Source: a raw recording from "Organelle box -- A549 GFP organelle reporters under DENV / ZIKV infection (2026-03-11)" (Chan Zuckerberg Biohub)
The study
Live A549 human lung adenocarcinoma cells, each well carrying one GFP-tagged organelle marker, were imaged in 3D every 6 hours on a spinning-disk confocal, either uninfected (two wells) or infected with Dengue or Zika virus. The collection allows one marker to be compared across these conditions; nobody chose this field for what it shows, and it may be uneventful.

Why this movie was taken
It is one of 18 uninfected control fields for this marker, from well A1; no virus was added. Left: GFP-tagged MAP1LC3B, a marker for autophagosomes, as a maximum projection that may not span the cells' whole depth (gamma 0.7; the brightest parts can saturate). Right: label-free phase of the same field, one plane. There are only 4 frames, at 0, 6, 12 and 18 h after the first; cells can move, divide or detach unseen between them. Scale 0.353 µm per pixel in the caption; no scale bar or clock is printed. Contrast is fixed; bleaching, drift and focus are not corrected. Fields of one well may overlap and are not independent replicates.

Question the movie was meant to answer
In uninfected cells, do the amount and distribution of the MAP1LC3B signal, and the cells' number, shape and position, change over 18 h, and if so how?

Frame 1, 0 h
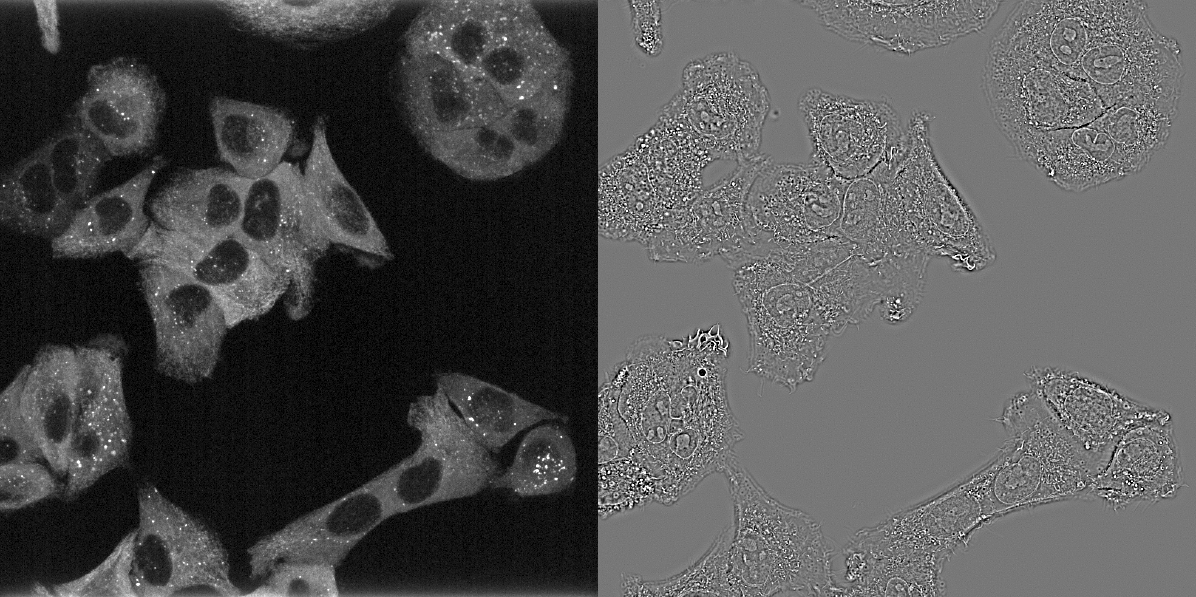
These A549 cells are running basal autophagy, the recycling pathway that MAP1LC3B reports. From other work, LC3B circulates as a soluble cytosolic form until it is conjugated to phosphatidylethanolamine on growing phagophores. It then stays with the autophagosome until fusion with a lysosome, where the inner-membrane pool is degraded and the outer pool is recycled. Diffuse GFP therefore mostly reports the soluble reserve, and puncta probably mark autophagosomes or young autolysosomes, though LC3 caught in p62 aggregates can look alike (PMC6625982). With no virus added, the series asks how far this balance drifts on its own, the baseline for judging Dengue or Zika.

At 0 h most LC3B is soluble: it fills the cytoplasm and leaves the nuclei darker, and the few puncta over nuclei probably lie above or below them in the projection. Autophagic load differs between neighbours. Many cells hold a few small puncta, and the upper cells of the upper-right island hold more. One cell at the free side of the lower-left cluster has about four times the field's density of bright puncta, and a compact cell at the end of the lower chain has a cluster of unusually large ones. That could mean more autophagosome formation or slower lysosomal clearance; one time point cannot separate them. The cells are adherent, in islands with open substrate between them, though the upper-left group already touches the central island. Phase shows intact nuclei with nucleoli and no obvious mitotic rounding.

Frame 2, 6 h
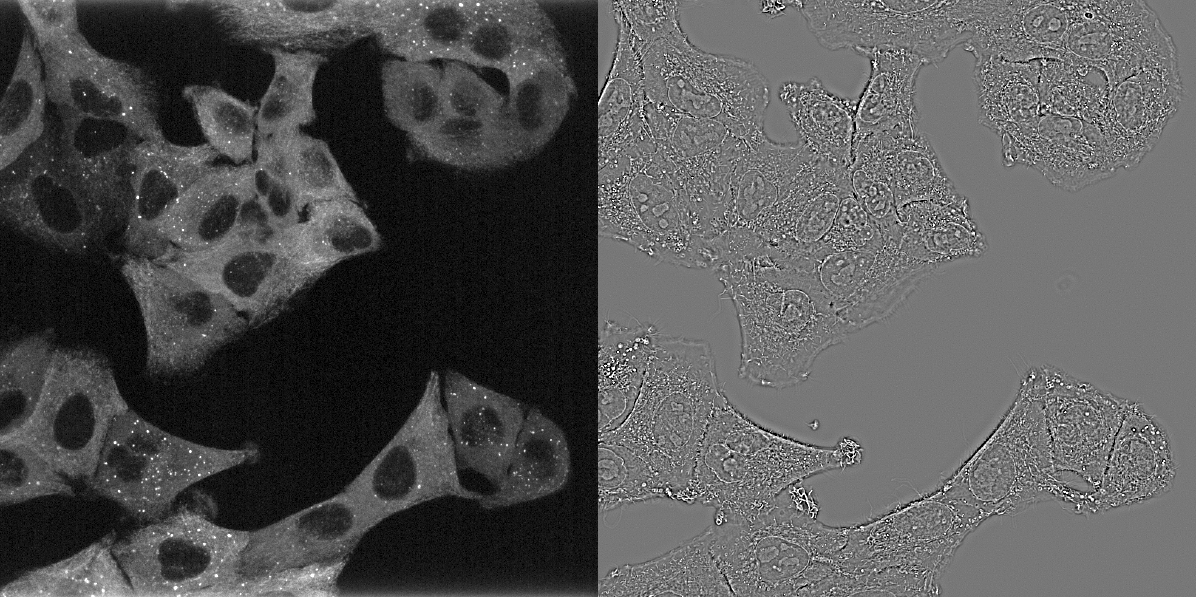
The cells keep basal autophagy running while they close ranks. LC3B stays mostly soluble: GFP brightness per cell area is unchanged, with scattered puncta and no field-wide shift toward them. The gap between the upper-left cells and the central island, which touched only at one side before, is now filled; a cell bridges the central island to the cells above, and the lower-left cluster meets the lower chain. Cells now cover about 52% of the field instead of 43%, but nuclei in view rise in step, from about 26 to 31, so the average area per cell is unchanged. More cells, rather than flatter ones, probably explain the gain, with crawling driven by actin protrusion rearranging them.

More nuclei now lie in the central island, including two small dark nuclear profiles that phase places within one outline, so they may be a single lobed nucleus. Recent division or arrival is possible for the others; no mitosis was caught.

Puncta load remains uneven. A heavily loaded cell persists in the lower-left cluster, probably the one seen earlier, now tapering into the gap. At the chain's end, the outermost cell no longer has its cluster of very large puncta and holds about as many small ones as its neighbour, so its large structures were probably cleared or dispersed, unless the two cells traded places. Since autophagosome half-life is put at only 5–10 min (PMC3317731), a persistent load would imply sustained supply or slow clearance.

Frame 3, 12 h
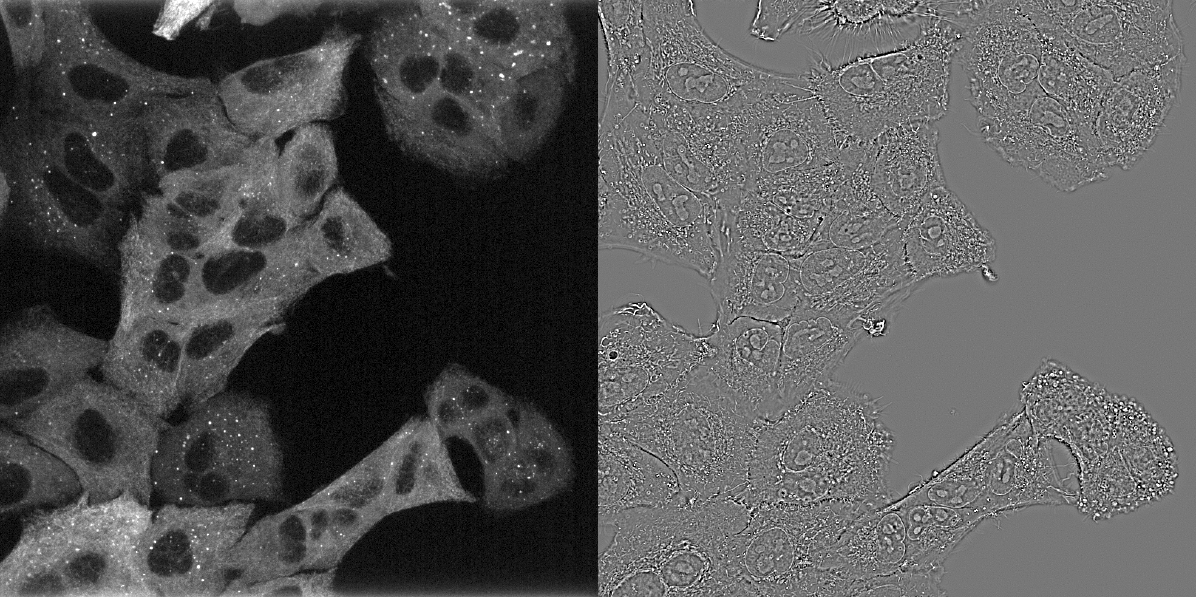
The cells keep gaining ground, and basal autophagy still shows no field-wide shift: LC3B remains mostly soluble with scattered puncta. Proliferation now probably shows in the chain. Its two large nuclei at 6 h, about 160–210 µm², are replaced by four smaller ones of about 90–130 µm² in the same stretch, as expected if both cells divided in between, although no mitosis was caught. Two nuclei with a boundary between them also occupy the lower central island where one sat before; there, division or rearrangement could explain it. Lobed nuclei in several cells, and one cell near the top with two nuclei pressed together, weaken close pairs alone as evidence of division.

The central island now meets the lower-left cluster. The heavily loaded cell there has exchanged its tapered tip for a broad, fan-like free edge, probably through actin-driven spreading. Its multilobed nucleus, dim cytosol and many puncta make it recognisable. It holds roughly as many puncta as at 6 h, but smaller and fewer bright ones over a larger area, so its load has lasted while easing. That fits sustained formation or slow clearance, without telling which.

Load changes elsewhere: bright puncta are again prominent in the upper-right island, as at 0 h after a dip at 6 h, while the chain-end cells hold fewer prominent ones and look beaded at their surface. At the top edge, a cell bordered by radiating retraction fibres has pulled in, breaking the 6 h bridge, perhaps rounding for mitosis or detaching.

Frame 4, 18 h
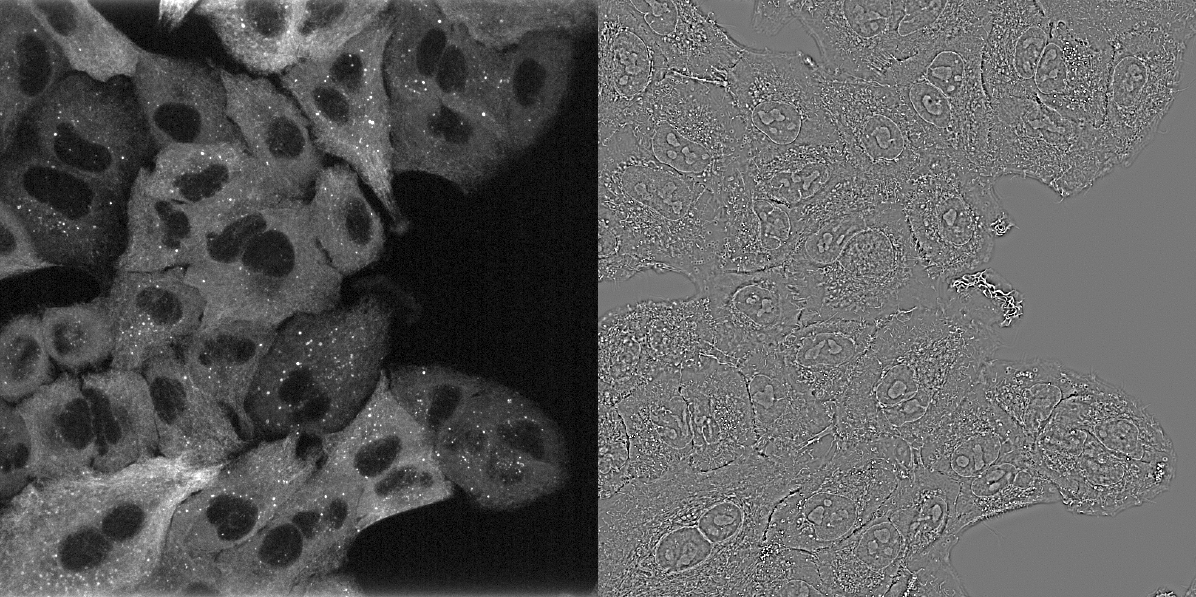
The cells have closed into a nearly continuous sheet over about 72% of the field, with basal autophagy still running. The upper-right island, barely touched by a thin lamella before, now meets the central one along a broad border, and the heavily loaded cell has spread into the gap between the central island and the chain, joining them. Its dim cytosol, lobed nucleus and many puncta suggest it is the same cell, so a raised load has probably lasted 12 h or more through migration. Its bright puncta are now about twice as dense as in the field. Many small ones lie toward its free side, perhaps newer autophagosomes.

Elsewhere load keeps shifting: prominent puncta thin out in the upper-right island, while they become more frequent in the chain and in the cell beside that island. LC3B otherwise remains mostly soluble, with the same brightness and puncta per cell area as before, giving a baseline that is stable overall but varies from cell to cell.

Proliferation probably supplies much of the sheet. In the lower-left cluster, where one large nucleus sat at 12 h, two nuclei now flank a straight new cell boundary like mirror images, the picture left by a recent division. Two nuclei also occupy the top edge where the retracted cell was, consistent with division or arrivals. Not every pair is a dividing cell: the bright lower-left cell and the one beside the upper-right island each hold two abutting nuclei with no boundary between them, as they probably did at 12 h. Lower-left cells are more numerous and compact.

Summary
Uninfected A549 cells run basal autophagy while multiplying into a sheet. From other work, soluble LC3B is lipidated onto forming autophagosomes, then degraded or recycled after lysosomal fusion. Here GFP-LC3B stays mostly cytosolic, with scattered puncta that probably mark autophagosomes or young autolysosomes.

At 0 h the cells form separate islands, a few cells carrying many puncta. By 6 h the islands begin to join, and a heavily loaded cell tapers into the gap beside the lower-left cluster. By 12 h the central island meets that cluster, this cell has a broad free edge, and the chain's two large nuclei have become four smaller ones. At 18 h it, or a closely similar cell, links the central island to the lower chain within a nearly continuous sheet.

Puncta prominence fluctuates elsewhere: the upper-right island is rich at 0 and 12 h and poorer at 6 and 18 h, while the chain gains bright puncta from 6 to 18 h. Division probably supplies much of the closure and migration rearranges the cells, but no mitosis was caught.

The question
The movie answers for this field. Cells cover about 43, 52, 59 and 72% of it at 0, 6, 12 and 18 h, while nuclei in view rise from about 26 to 31, 36 and 42 by eye. Average area per nucleus therefore stays near 750 µm²: the sheet grows by gaining cells, not by each cell spreading. A549 cells divide about every 21 h (PMC4964947), which would take 26 cells to about 47 in 18 h, so division alone could account for the gain, though immigration cannot be excluded. Cells change shape and position, and many in the lower left are more compact at 18 h.

GFP-LC3B brightness per cell area is flat, within about 3%, so the total in view rises only with the cells. Puncta density dips slightly after 0 h, from about 3.3 to 2.8 per 100 µm², then holds; their share of the signal stays within the range of three other uninfected fields, which also fill in at steady brightness. Individual cells and islands do change, in both directions. Bleaching is not evident but could be masked by new synthesis, and the projection may miss depth. Steady-state puncta cannot give autophagic flux, and fields from one well are not replicates.

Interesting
1. One cell, almost certainly followed from 6 to 18 h and probably from 0 h, combines many puncta, a lobed or multiple nucleus and a cytosol that dims. It keeps about 30–45 detected puncta, but its excess of bright ones over the field falls from about fourfold to 1.5–2-fold as it spreads. It may have sustained autophagosome formation, slow clearance or aggregates. Persistence is fairly certain, the cause unknown. Frequent imaging with tandem mCherry-GFP-LC3, a lysosomal marker and bafilomycin could separate these; a lipidation-deficient LC3 would test for aggregates.

2. Several cells show lobed or paired nuclei. Some pairs probably follow division: the chain by 12 h, and the lower-left pair flanking a straight boundary at 18 h. Others, with two abutting nuclear outlines and no boundary between them, are probably binucleate, from failed cytokinesis or fusion. Paired outlines are fairly certain, their history less so. DNA and membrane labels with imaging every few minutes would tell, and could test any link to LC3B load.

3. Phase-dense, convoluted clumps sit at free edges or retracting tips in each frame, largest at 18 h, about 30 µm long, at the edge of the thin lamella ahead of the loaded cell, where LC3B signal is faint. Folded membrane ruffles seem the likeliest reading; retraction remnants or debris remain possible, and a single migrasome would be far too small. Their presence is certain, their identity a guess. Fast imaging with membrane and actin markers, plus a death dye, could distinguish them.

